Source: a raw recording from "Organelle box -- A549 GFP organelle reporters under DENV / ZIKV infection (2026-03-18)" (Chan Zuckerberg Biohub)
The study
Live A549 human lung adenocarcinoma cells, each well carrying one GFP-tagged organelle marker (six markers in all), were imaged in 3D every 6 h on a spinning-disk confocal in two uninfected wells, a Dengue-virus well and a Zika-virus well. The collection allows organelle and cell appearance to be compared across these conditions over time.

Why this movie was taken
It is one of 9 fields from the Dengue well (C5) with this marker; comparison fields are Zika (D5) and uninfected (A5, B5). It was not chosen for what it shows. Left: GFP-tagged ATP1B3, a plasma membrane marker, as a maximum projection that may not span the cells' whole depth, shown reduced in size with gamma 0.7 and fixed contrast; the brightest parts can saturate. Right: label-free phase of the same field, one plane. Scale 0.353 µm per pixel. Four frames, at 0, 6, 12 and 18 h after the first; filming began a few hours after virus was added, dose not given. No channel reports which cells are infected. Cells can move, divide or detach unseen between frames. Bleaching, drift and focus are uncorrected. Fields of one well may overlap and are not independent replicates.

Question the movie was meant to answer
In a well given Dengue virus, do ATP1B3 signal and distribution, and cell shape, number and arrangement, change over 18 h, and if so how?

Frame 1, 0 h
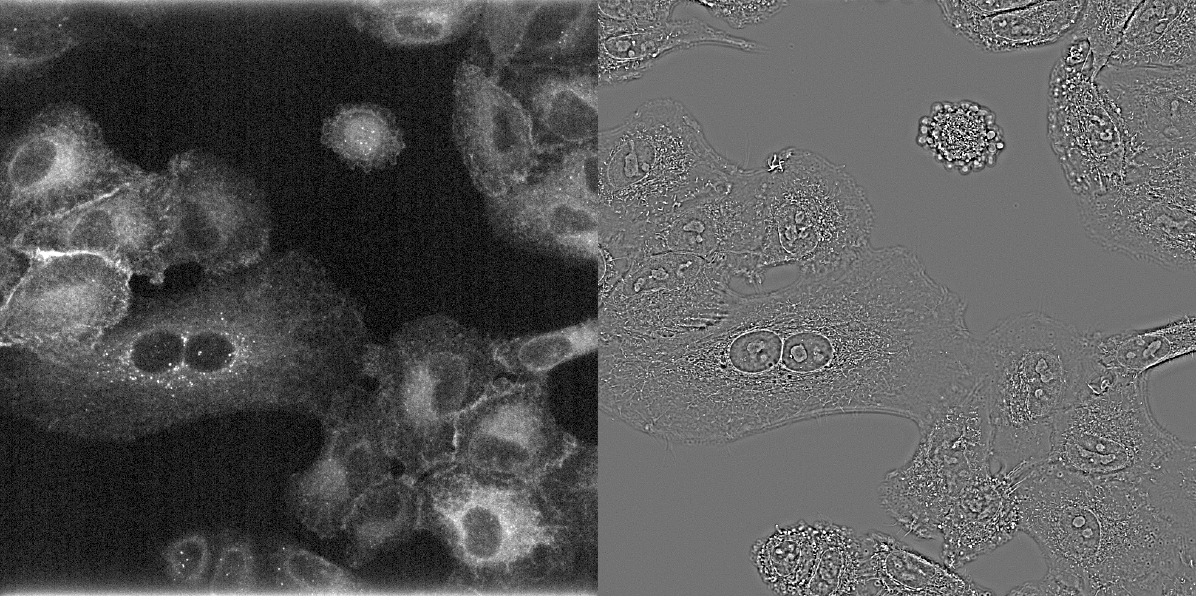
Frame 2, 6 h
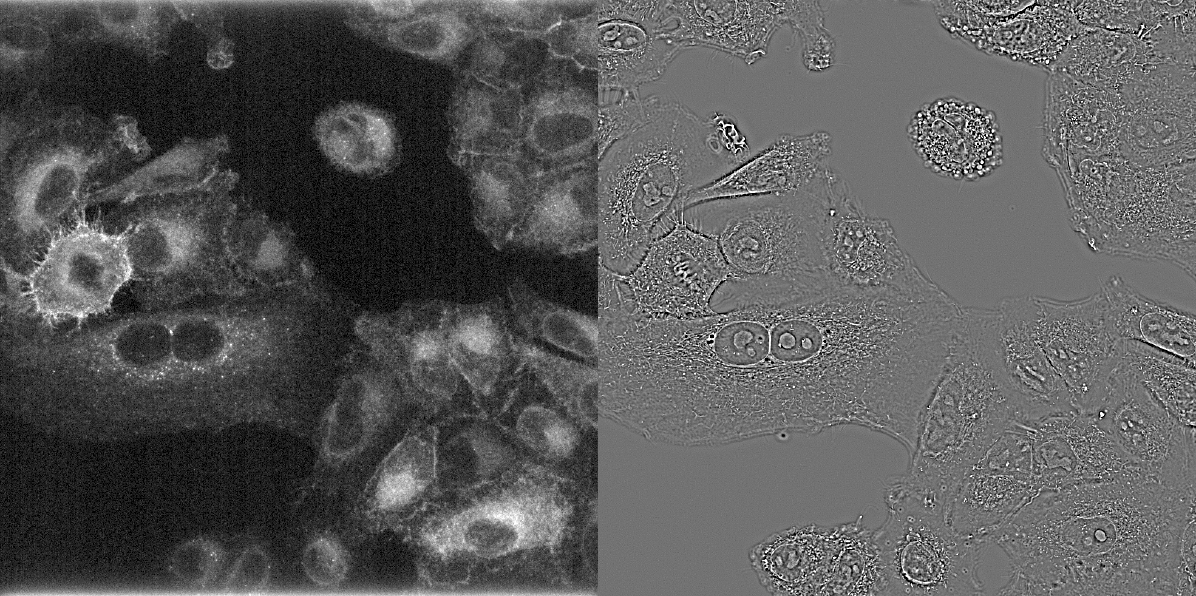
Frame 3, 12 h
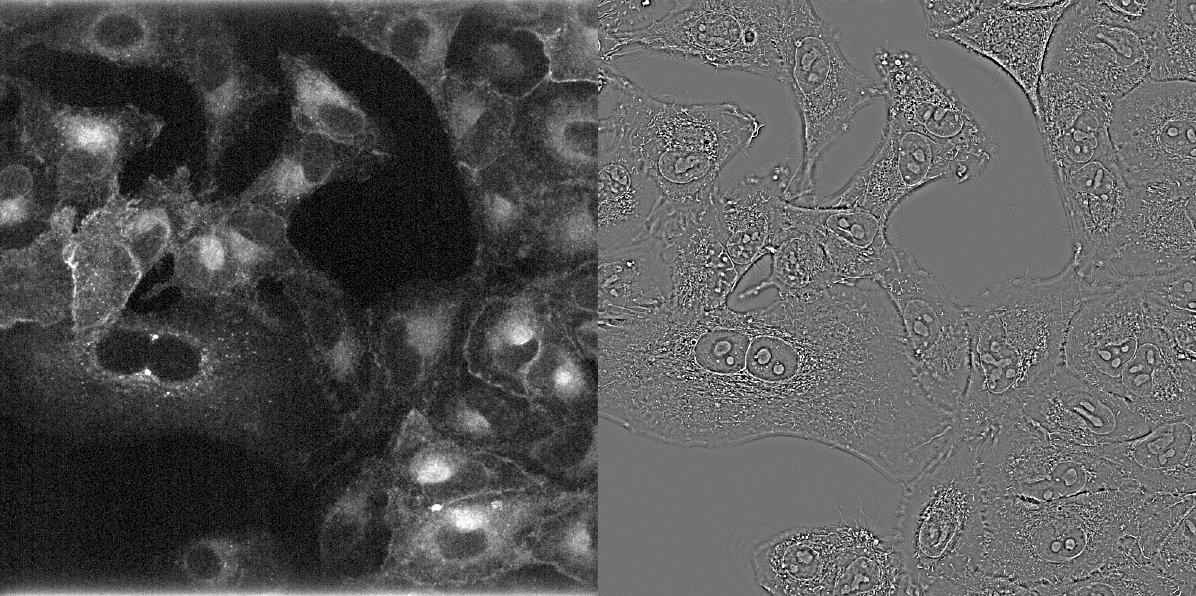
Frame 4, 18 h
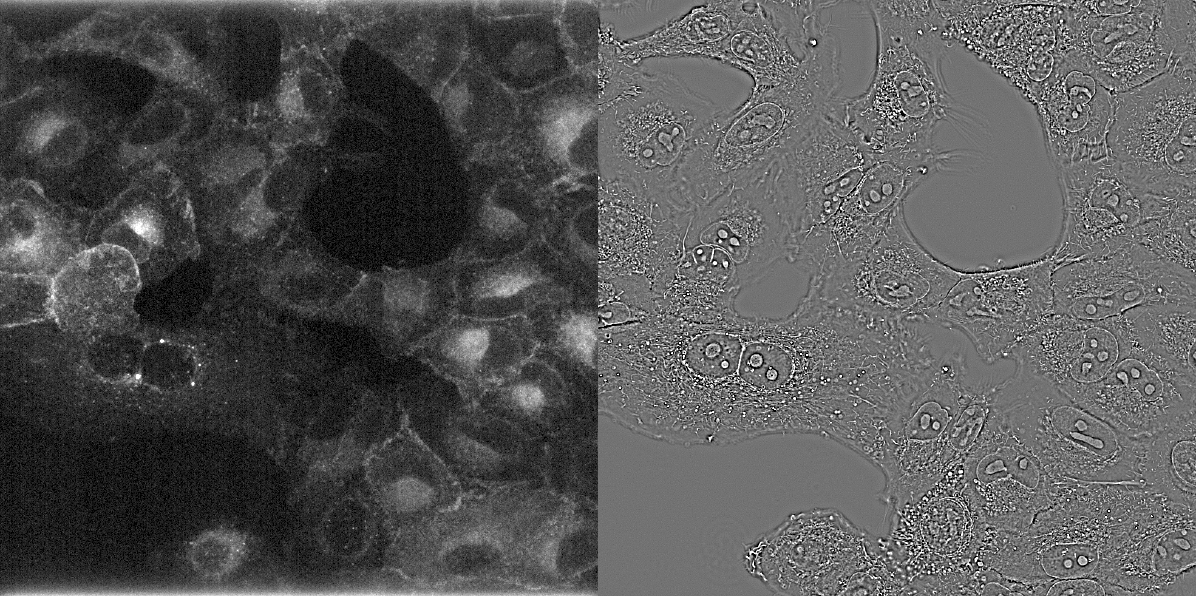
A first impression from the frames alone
ATP1B3 falls over contacts and cell bodies while a compact juxtanuclear pool takes a larger share. Frames: early cells have diffuse perinuclear haze and lined contacts; by 12 h many have a compact patch beside the nucleus and a fainter body, and by 18 h everything is dimmer. The comparison recorded in the summary finds a drop of about 28% here, a similar drop in another Dengue field and a Zika field, and steady or rising signal in three uninfected fields. Known: the β subunit must leave the ER with α and pass through the Golgi, and flaviviruses remodel the ER and can repress host translation. Inference: less synthesis plus slower exit from the Golgi or recycling compartment would give both changes, and loss of surface pump could alter cell volume and ion balance. Only one Dengue well and one Zika field were compared, so well, depth and focus effects remain open.

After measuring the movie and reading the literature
Pump marker dims, clusters beside nucleus after virus
In three filmed fields given Dengue or Zika virus, a green tag on a cell-surface salt pump faded by about a third over 18 hours and, in about two thirds of the cells measured, stood out as a patch beside the nucleus, compared with under a third of cells in three virus-free fields; whether this patch is the virus's own replication site was not tested.

What is not tested comes first. No stain marks virus, ER, Golgi or cell surface; each virus has one well; nobody counted dented nuclei blind. Cause and patch identity are therefore inference.

ATP1B3 is the beta3 subunit of the sodium pump. In uninfected A549 cells the tag marks edges, a broad haze beside the nucleus and a nuclear rim. In the Dengue field, by 12 h many cells show a compact patch beside the nucleus, and by 18 h the field is dimmer.

Mean signal in phase-masked cells falls 32% here, 36% in a second field of the same well and 36% in a Zika field; three uninfected fields stay within 3%. A GFP-based mask narrows the contrast: infected fields fall 30-39%, but uninfected fields also fall 9-19%. Extra dimming in all 3 infected fields survives; its size depends on the mask. Edge signal weakens 19-37% against -10% to +2% without virus. That does not show selective loss from contacts.

Among outlined cells, patch/median exceeds 3 in 5 of 24 Dengue-well cells at 0 h and 24 of 38 at 18 h, 12 of 17 Zika-well cells at 18 h, and 15 of 51 uninfected cells at 18 h. Outlines were rough and not blind, and uninfected 0 h cells were not outlined. Uninfected 18 h cells already exceed Dengue 0 h cells, so some of the rise may come with time. In the field-wide peak count, this movie at 18 h (9/87) is close to uninfected (17/218); its excess is at 12 h (17/80).

The 'larger share' is not supported overall: bright-region share falls in all three infected fields, and top-5% share rises in two of three. The patch is more prominent against a dimmer surround.

In chosen examples the patch lies over a granular mass pressed against or into the nucleus. This resembles the perinuclear compartments into which Zika and Dengue concentrate ER (PMC10754076) and one-sided Zika clusters in A549 cells (PMC13288479). Repressed host translation could add dimming. Golgi retention remains a live rival, and patch area overlaps controls.

The maximum projection may miss depth, and phase sharpened more in infected fields; projection, focus or cell thinning could produce part of both dimming and patch contrast.

The record has no paper, and searches found no ATP1B3 redistribution in flavivirus infection. What remains new is modest: a known kind of viral rearrangement, probably seen through a pump reporter, in three fields from two infected wells.

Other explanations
(a) First reader's Golgi or recycling-compartment retention with less synthesis: about 0.3 as main patch content. It fits a compact juxtanuclear patch equally well in GFP alone. Against: Golgi becomes more dispersed at the Zika compartment surface or core in another cell line (PMC13517270); in chosen crops the patch is broad and fills the nuclear dent. The two can coexist. (b) Focus, depth or maximum projection: about 0.15 as the main cause and likely a contributor. Phase SD rose in infected fields (27.1 to 33.4, 26.7 to 33.4, 27.5 to 36.5) and less or not in two uninfected (24.7 to 27.4; 25.1 to 23.4), though cell cover also affects it. A projection missing part of the depth, or cells thinning, can dim the body and make a thick juxtanuclear region stand out. Against: two separate infected wells agree and granular masses appear in phase as well; phase is one plane, so this is not decisive. (c) Bleaching: unlikely as the cause of the infected/uninfected difference, but it could explain the 9-19% uninfected fall under the GFP mask. (d) Spreading/crowding: contributes; A5_2 reaches 90% cover without phase-mask dimming, though 6 of its 19 outlined cells have patches. (e) Well or clone difference: not excluded, one well per virus. (f) Bystander/interferon response: not tested.

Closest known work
Nearest, PMC10754076 (opened, passages): Zika, and Dengue in its supplement, concentrate ER in large perinuclear compartments and leave ER sparser elsewhere. Same: perinuclear gathering with a thinner remainder. Differs: ER marker with viral staining; no ATP1B3 in passages read. Left as new: only that an ATP1B3 reporter dims and shows more prominent patches in these wells. PMC13288479 (opened, passages): West Nile and Zika replication vesicles cluster on one side of the nucleus in A549 cells; viral/host stains, not ATP1B3, not Dengue. PMC13517270 (opened, passages): Zika compartment by the nucleus recruits ER and Golgi; other cells. PMC8699624 (opened, passages): toroidal Zika viroplasm with centrosome and Golgi. PMC5225315 (opened, passages): Dengue and Zika repress host translation, Dengue shown in A549; no ATP1B3 in passages read. PMC8192048 (opened, passages): ER folding is rate-limiting for pump delivery. PMC7363852 (opened, searched terms): pump inhibitors block Zika; no beta3 localisation found. PMC7073107 (not opened, abstract): high CO2 retains pump beta subunit in ER and lowers surface pump in alveolar cells.

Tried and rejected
Bright-region share: falls, opposite to the claim, in infected and uninfected fields. Top-5% share: rises in 2 of 3 infected fields. Relative top-hat patches: DENV_8 29 to 44, DENV_7 31 to 48, ZIKV_1 38 to 53, but A5_2 also 31 to 46. Polarity and min/max around nuclei: no infected/uninfected difference at 18 h. Patch area: overlaps. GFP-mask mean: uninfected also dims 9-19%. Giant binucleate cell: cytoplasm 22.1 to 10.4 below the nuclei and 41.2 to 13.3 at right (box may include neighbours); it forms bright dots, not a patch. Corrected from my first version: uninfected dimming under the GFP mask, the background drift, and 'no patches' in crowded uninfected cells.

